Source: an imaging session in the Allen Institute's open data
# Four somatostatin neurons and a wandering eye

An inhibitory neuron in this mouse's visual cortex all but ignored one photograph while the eye was at rest. When the eye was turned by roughly six degrees, the same photograph became the cell's best stimulus and drove it about thirteen times as strongly. A second neuron in the field, and probably a third, also depended on where the eye pointed, each in its own way.

All were somatostatin-expressing (Sst) interneurons, a class often described as summing the activity around it and returning a blanket of inhibition. The four cells recorded here were more particular than that. They were nearly silent without something to look at. Each favoured a few pictures and answered more strongly when the mouse was aroused, and three answered more strongly on the fifth showing than on the first. During a continuous film they behaved much more like one population. Four cells in one mouse are a case study, and every number below should be read that way.

## The circuit and the experiment

Other work has established the wiring. Sst cells in the upper layers of cortex are excited by pyramidal neurons, including distant ones whose axons run horizontally across the map of visual space (Adesnik et al., 2012; Hakim et al., 2018). They inhibit pyramidal dendrites in return. They also trade inhibition with interneurons that express vasoactive intestinal peptide (VIP). Sst cells favour strong stimuli and VIP cells weak ones (Millman et al., 2020).

The cells here, called A to D, lay 275 micrometres deep in the primary visual cortex of a five-month-old male mouse. Their calcium signals were imaged 31 times a second. For an hour the head-fixed mouse watched one of eight natural pictures flash for a quarter of a second, every three quarters of a second, and earned water by licking when the picture changed. A few flashes were omitted. The mouse had trained on other pictures, and this was its third session with these, so they were neither new nor long familiar. Five minutes of grey screen came before and after the task, followed by ten showings of a 30-second film.

The mouse barely ran, exceeding 5 cm/s for 0.2% of the task, so locomotion can explain little here. It was an impatient worker. It began a bout of licking about every four seconds and spoiled 620 of 790 trials by licking early. In the first 54 minutes it caught 86 of 111 changes, against 3 false alarms on 14 sham changes, and then it stopped working.

Responses are given as percentage increases in fluorescence, allowing for what lingers from the previous flash. A large constant background makes these percentages smaller than the true changes, so ratios mean more than absolute sizes. Ranges and lists of four numbers refer to cells A to D.

## Silent on grey, selective among pictures

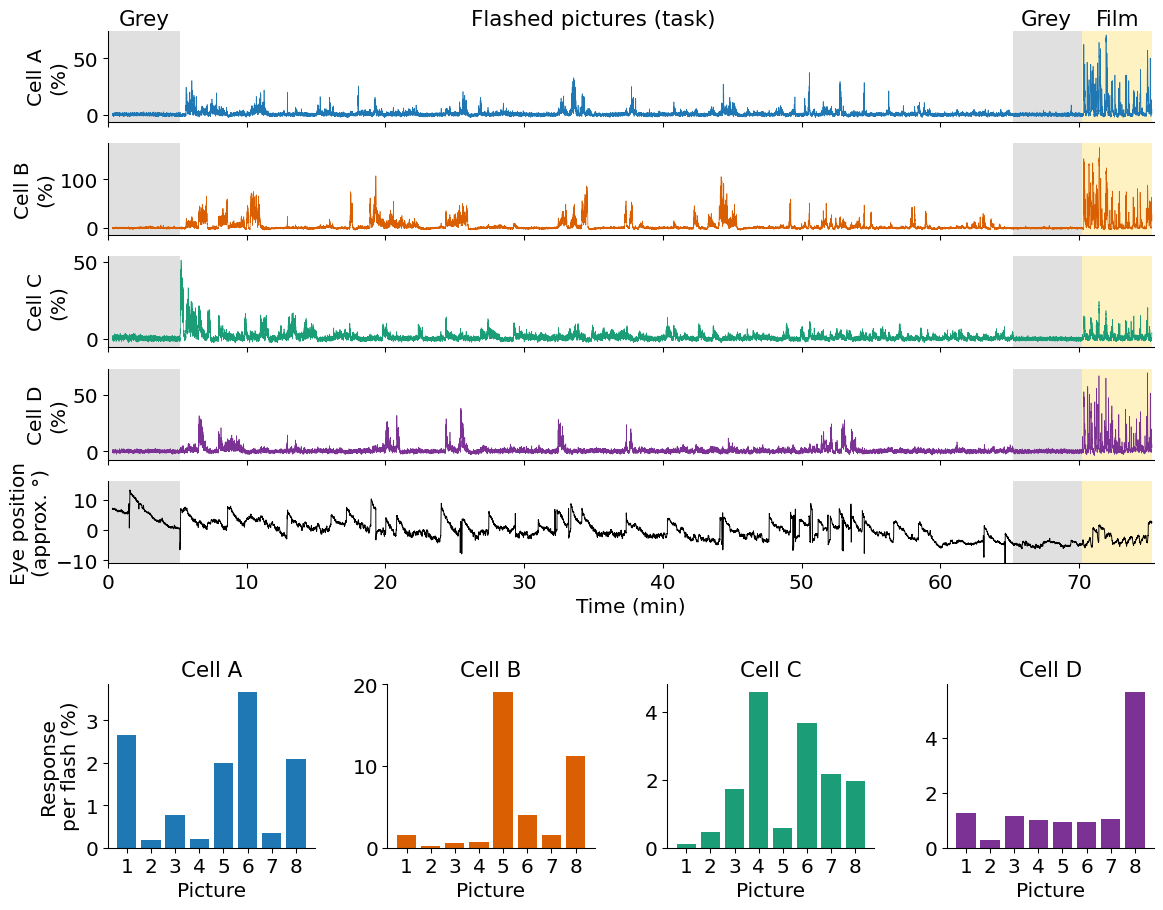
The upper traces show the whole session. In almost ten minutes of grey screen, no cell spent more than about 0.1% of its time over 5% above rest. During the task the cells spent 5–23% of their time there, and during the film 14–52%. The small fluctuations on grey were mostly imaging noise, with a mean pairwise correlation of 0.06, and nothing resembled the bursts that pictures evoked. Imaging can miss sparse or steady spiking, so silence here means an absence of calcium bursts.

Every cell responded to flashes, reaching half its peak 120–205 ms after picture onset. Each had a different best picture, as the bars show. Counting as preferred any picture that gave at least half the best response, A preferred four, B and C two each, and D one. The sets overlapped, with picture 8 preferred by three cells. These profiles held from the first half of the task to the second, with correlations of 0.68–0.98.

Because the preferences differed, each cell added information. On a single flash, in stretches of the task held out for testing, one cell identified the picture 23% of the time on average. Two cells reached 35%, three 45% and all four 54%. Chance is 12.5%, and shuffled data never exceeded 19%. The mouse's eye, licking and running together gave only 14%, and brain motion 11%. Nor did the tuning leak in from surrounding tissue, since doubling the correction for that signal, or dropping it, left the responses almost unchanged.

Cells that all averaged the same pyramidal population would share their preferences. These four probably draw on partly different sets of pyramidal cells, which may differ in the features they prefer or in the part of the screen they see.

## A few degrees of gaze change what a cell prefers

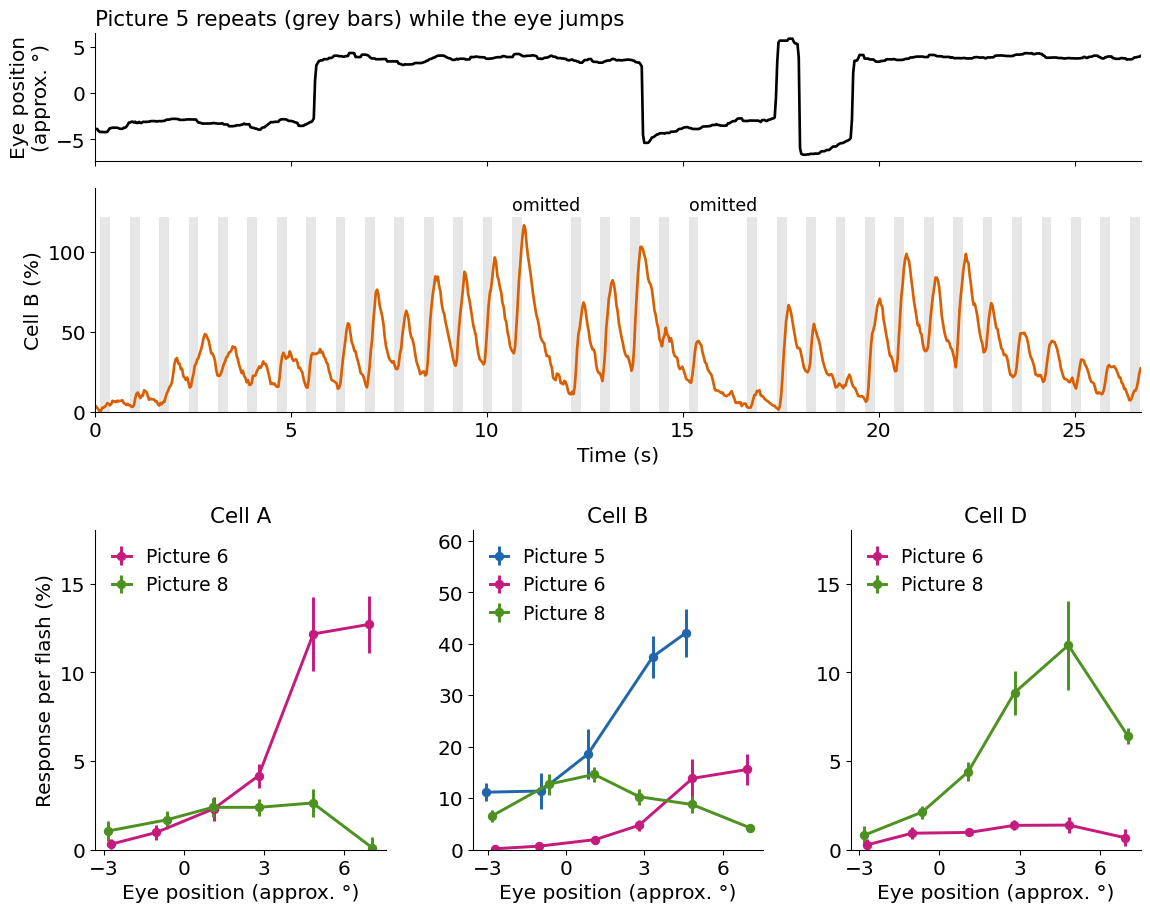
The eye made 65 rapid horizontal jumps, or saccades, during the task. A typical one covered about 8°, and 44 went in the same direction. After such a jump the eye crept back, getting halfway in about 30 seconds. The same picture therefore fell on different parts of the retina for many flashes at a time. The angles are estimated from the size of the eye and could be off by a quarter or more.

In the example at the top, cell B's response to an unchanging picture rises when the eye jumps one way, collapses when it jumps back, and returns with the next jump. The curves below show the dependence over the whole working period, with standard errors.

The eye was near its resting position for 47% of those flashes and displaced, typically by about 6°, for 19%. Displacement raised cell A's response to picture 6 from 0.8% to 10.4%. It raised B's response to picture 5 from 11% to 38%, and D's response to picture 8 from 2.2% to 9.7%. It could also reorder preferences. With the eye at rest, B gave 12.6% to picture 8 and 0.6% to picture 6. With the eye displaced it gave 8.5% and 12.3%.

Saccades tend to come when the pupil is widening, so arousal is the obvious rival, and most of these effects do have the same sign. But the large differences survived when pupil size was restricted to a middle range, and they persisted more than ten seconds after a saccade. One movement could also push two cells in opposite directions. Across six saccades in the usual direction during picture 8, D rose every time, on average from 2.9% to 14.7%, while B fell on average from 17.8% to 7.2%. A shift in focus would not raise one cell's response to one picture and lower its response to another. Similar eye positions on the grey screen evoked no bursts.

The dependence also had predictive power. For 22 saccades during effective pictures, the step in each cell's response followed the step expected from other stretches of the task (rank correlation 0.66, p < 0.001). It was unrelated to the change in pupil size (−0.01). Picture identity alone predicted 12% of the flash-to-flash variance in A, 31% in B and 30% in D. Picture and eye position together predicted 37%, 53% and 41%.

The case is firm for A and B, where gaze still improved prediction after arousal, movement and elapsed time were allowed for. In D that further improvement was uncertain. Cell C gave no reliable evidence. Its resting brightness above its surroundings fell by almost two thirds during the task while D's rose, probably as the focus drifted, and that decline dominated C's responses. Knowing eye position also did not improve the simple readout of picture identity.

The likely mechanism is ordinary optics: a saccade slides an edge or a patch of texture into the region that excites the cell. If so, these Sst cells are sensitive to the layout of a scene on a scale of several degrees, however widely they collect input. Receptive fields were not mapped, so this remains an inference, and an eye-position signal that interacts with vision cannot be excluded.

## Arousal amplifies vision but adds little alone

With picture, gaze and elapsed time held constant, a 25% wider pupil went with responses 1.3, 1.6, 1.5 and 2.2 times as large. Allowing for licking and small movements as well cut A's figure to 1.1 and changed the others little. Even the mouse's fruitless guesses left a mark. On the two flashes after an unrewarded lick bout began, preferred responses rose by 18% in A, 28% in B and 31% in D. The 11% rise in C was not reliable. Fluctuations in response best matched the pupil about half a second later, which argues against extra light through a wider pupil as their cause.

The effect needed visual drive. A brief dilation added 5.3 percentage points to B's activity during preferred pictures, 0.6 during other pictures and 0.5 on grey, although the dilations on grey were larger. A and D gained about one point during preferred pictures and nothing detectable on grey.

When the mouse gave up for the last six minutes, preferred responses fell to about a third of their earlier size or less. The eye had also drifted to the far end of its resting range by then. Compared at similar eye positions, responses were still only about half their earlier size in A and B, three quarters in C and under a third in D. The collapse seems to reflect both a quieter brain and a different view.

Running is known to increase Sst activity during visual stimulation while doing little in darkness (Pakan et al., 2016), particularly for large stimuli (Dipoppa et al., 2018). This session shows a similar rule in an animal that barely ran. It does not fit the simplest disinhibition scheme, in which arousal excites VIP cells and so shuts Sst cells down. More probably, arousal strengthens the visual responses of the pyramidal cells that feed them, or brings Sst cells nearer to a threshold that only visual input can cross.

## The strongest responses come after the decision

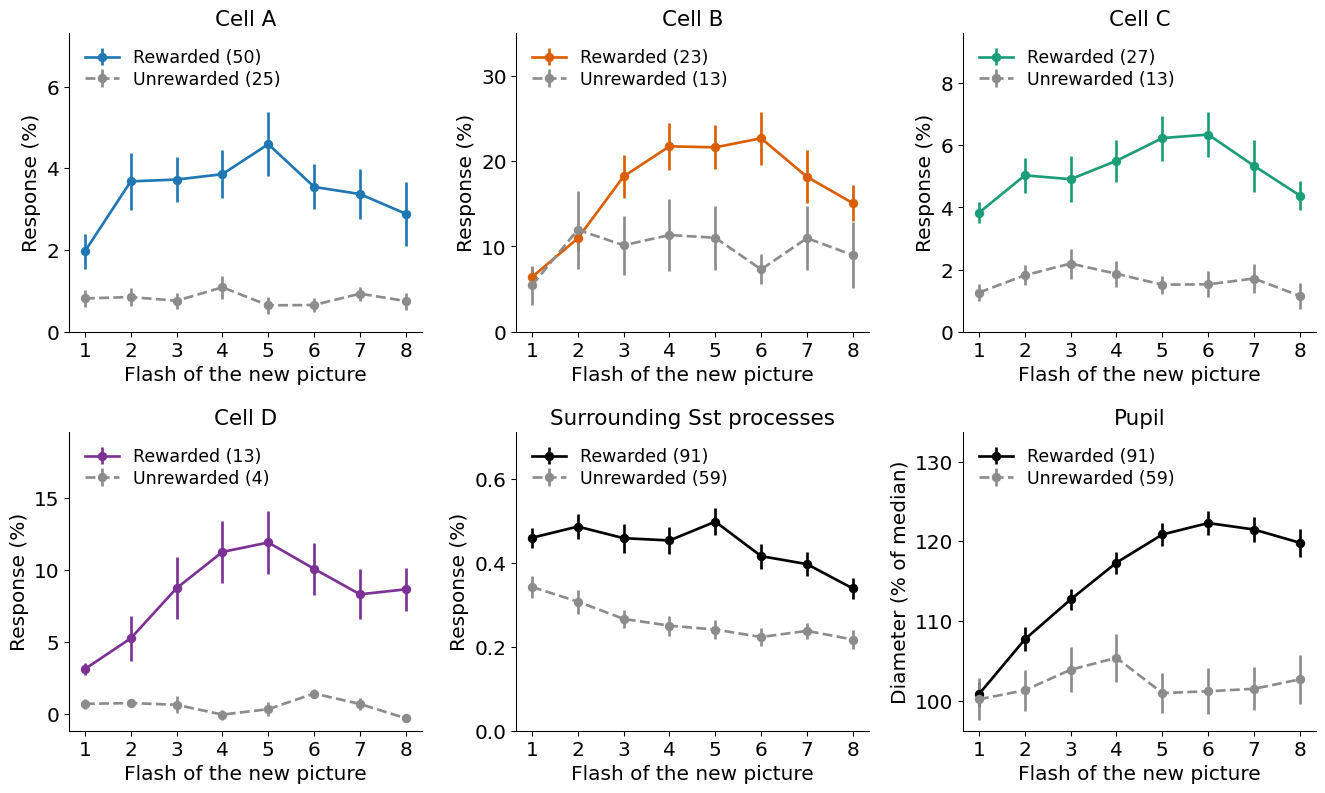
The first four panels follow each cell through the opening flashes of a preferred picture, with the number of changes in brackets. In A, B and D, responses to the fourth through sixth flashes were 1.9, 3.0 and 3.4 times the response to the first (each p < 0.01). Preferences were judged mostly from repeats, which favours growth. With all eight pictures counted, these cells still grew 1.7, 2.9 and 1.7 times, reliably in A and B, whereas C's apparent 1.5-fold growth vanished.

The four cells identified the picture on 40% of first flashes and 59% of these later ones, a gap that lingering calcium may widen. The strongest responses thus came two to four seconds after the change, whereas the mouse typically licked at half a second.

Growth was largest after reward, when the pupil widened by about 20% over a similar time. A and D showed none after unrewarded changes, but that is a weak test of reward. Of those 59 changes, 34 came after the mouse had quit, and the two cells barely responded even on the first flash. Beyond about twenty seconds into a run of one picture, A and D were back near their first-flash level. Cell B was different. Its response doubled even after the 13 unrewarded changes to its preferred pictures, and it remained twice the first-flash size late in a run.

Growth was not a property of the whole Sst population. Like C, the faint glow of Sst processes around the cells showed none. Both instead answered a changed picture 1.8 times as strongly as the flash before, so other Sst cells may well share C's preference for change.

Taken together, the four cell bodies were still poor reporters of the task itself. On a scale where 0.5 is chance and 1 is perfect, they separated a change from the preceding repeat with a score of 0.61. Their first-flash responses separated hits from misses at 0.69, but at only 0.61 (p = 0.09) within the period when the mouse was working.

Arousal after reward probably contributes to the build-up, but the pupil accounts for only part of it. Its usual link with A, B and D predicts growth of 1.3, 1.4 and 1.8 times after rewards, against the twofold to nearly fourfold observed. The rest may be sensitisation to the repeating picture, which is clearest in B. Sst cells in visual cortex are known to include both sensitising and depressing types (Heintz et al., 2022), and in somatosensory cortex the excitatory synapses onto them strengthen with rapid use (Stachniak et al., 2023). Whether that strengthening can bridge half-second gaps is not shown here. The calcium indicator could also exaggerate growth, because it brightens disproportionately as calcium accumulates.

## A missing picture evokes almost nothing

None of the cells signalled the 152 omitted flashes. When a preferred picture failed to appear, fluorescence simply went on decaying, and stood at 12–26% of the previous response when the next was due. The mouse did notice something. When it had not licked for a second and a half, it began licking on 54% of flashes that followed a gap, against 25% of ordinary repeats, as though the returning picture were a new one.

The returning picture drove the cells less than before. Cell A gave only 44% of its previous response and was still at 67% one flash later. The others gave 64–73%, but their dip depended on how lingering calcium was allowed for, so only A's is secure.

VIP cells ramp up during omissions of familiar pictures in this task, though hardly at all with novel ones (Garrett et al., 2020). Their inhibition could outlast the gap and weaken A's next response. That is a guess, since no VIP cells were recorded and these pictures were only partly familiar. The gap may simply let accumulated facilitation fade.

## A film binds the four cells together

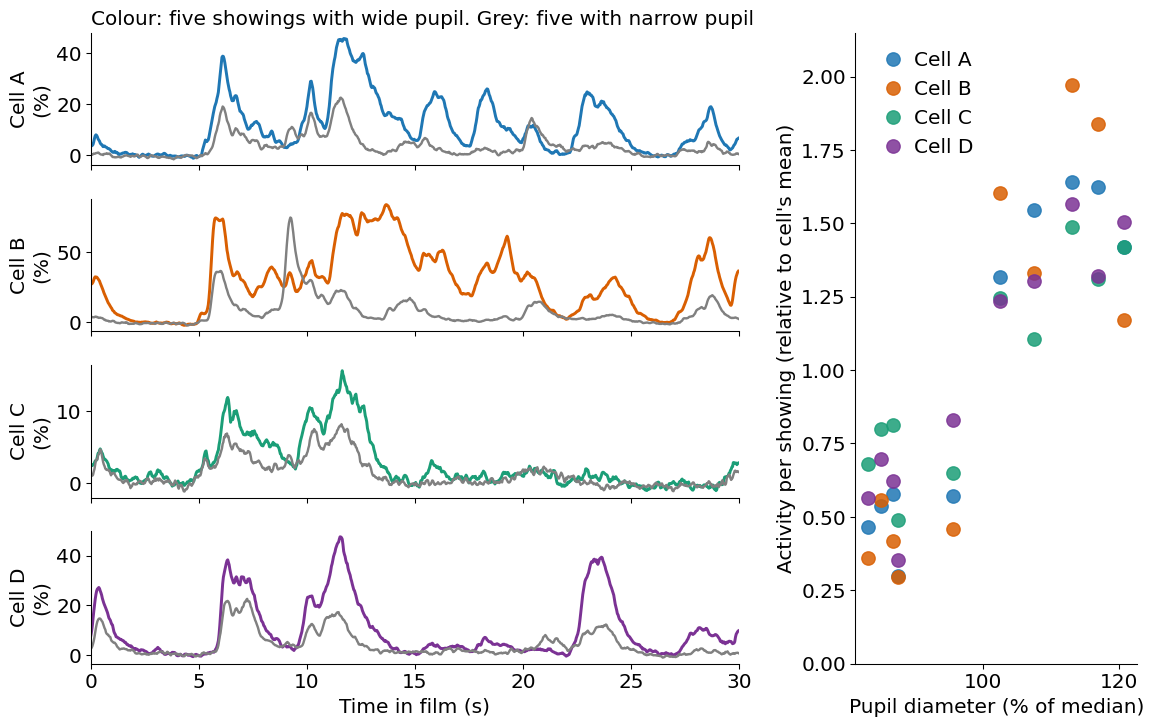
The largest signals in A, B and D came after the task, when the mouse was neither licking nor running. Mean activity during the film was 7.9, 4.4, 1.6 and 6.6 times the task average. Part of this is expected, because the film had no blank intervals and the task included ineffective pictures. Against each cell's best picture, the film was three times as effective for A, 1.5 times for D and about equal for B. It was weaker for the fading cell C.

The more striking change was in coordination. The mean correlation between cells rose from 0.21 in the task to 0.65 in the film. All four were quiet from about two to five seconds into the clip, surged at six seconds, and were active again at ten to twelve. They diverged later, and the correlation fell from 0.75 in the first 14 seconds to 0.41 in the remainder. Each cell's time course repeated across showings, with correlations of 0.33–0.63, where shuffling gave less than 0.2. Together they identified which of the film's 30 seconds was playing 17% of the time, against 3% by chance.

The cells also waxed and waned together between showings. Activity was 1.9–3.8 times as high in the five showings with the widest pupil as in the other five, and it tracked pupil size with correlations of 0.84–0.94. It sagged from the fifth showing to the ninth and recovered on the tenth, when the pupil widened again, which argues against simple fatigue. Gaze shifted in several of the aroused showings too, so the two influences cannot be fully separated. The scaling was not uniform either: B's peak at nine seconds was larger in the narrow-pupil showings.

Only about a third of the coordination was locked to the film itself. When one cell was compared with another on a different showing, the correlation fell to 0.22. The rest came from shared fluctuations in how strongly the cells answered a given scene. These went beyond the large swings in arousal, because the correlation was still 0.64 within the narrow-pupil showings. A plausible guess is that some scenes drive the inputs of all four cells at once, and that moment-to-moment changes in brain state then scale them together. The film's content was not available to test this.

## What the four cells suggest

In this session Sst activity depended on what fell on the retina, how aroused the mouse was and, in at least one cell, how long the picture had been repeating. If the calcium signals reflect inhibitory output, a still scene brings inhibition from a scene-specific set of Sst cells, and one eye movement can change that set. Parts of this one film recruited all four together, much more like the familiar blanket.

These were the only four cells isolated in a field where other, dimmer cell bodies were visible, so they probably overrepresent active cells. That all four responded says little about how many Sst cells respond to nothing. One session also cannot show what familiarity with the pictures contributed. It does show that a good part of the apparent noise in an interneuron's response can be predicted from where the animal is looking.

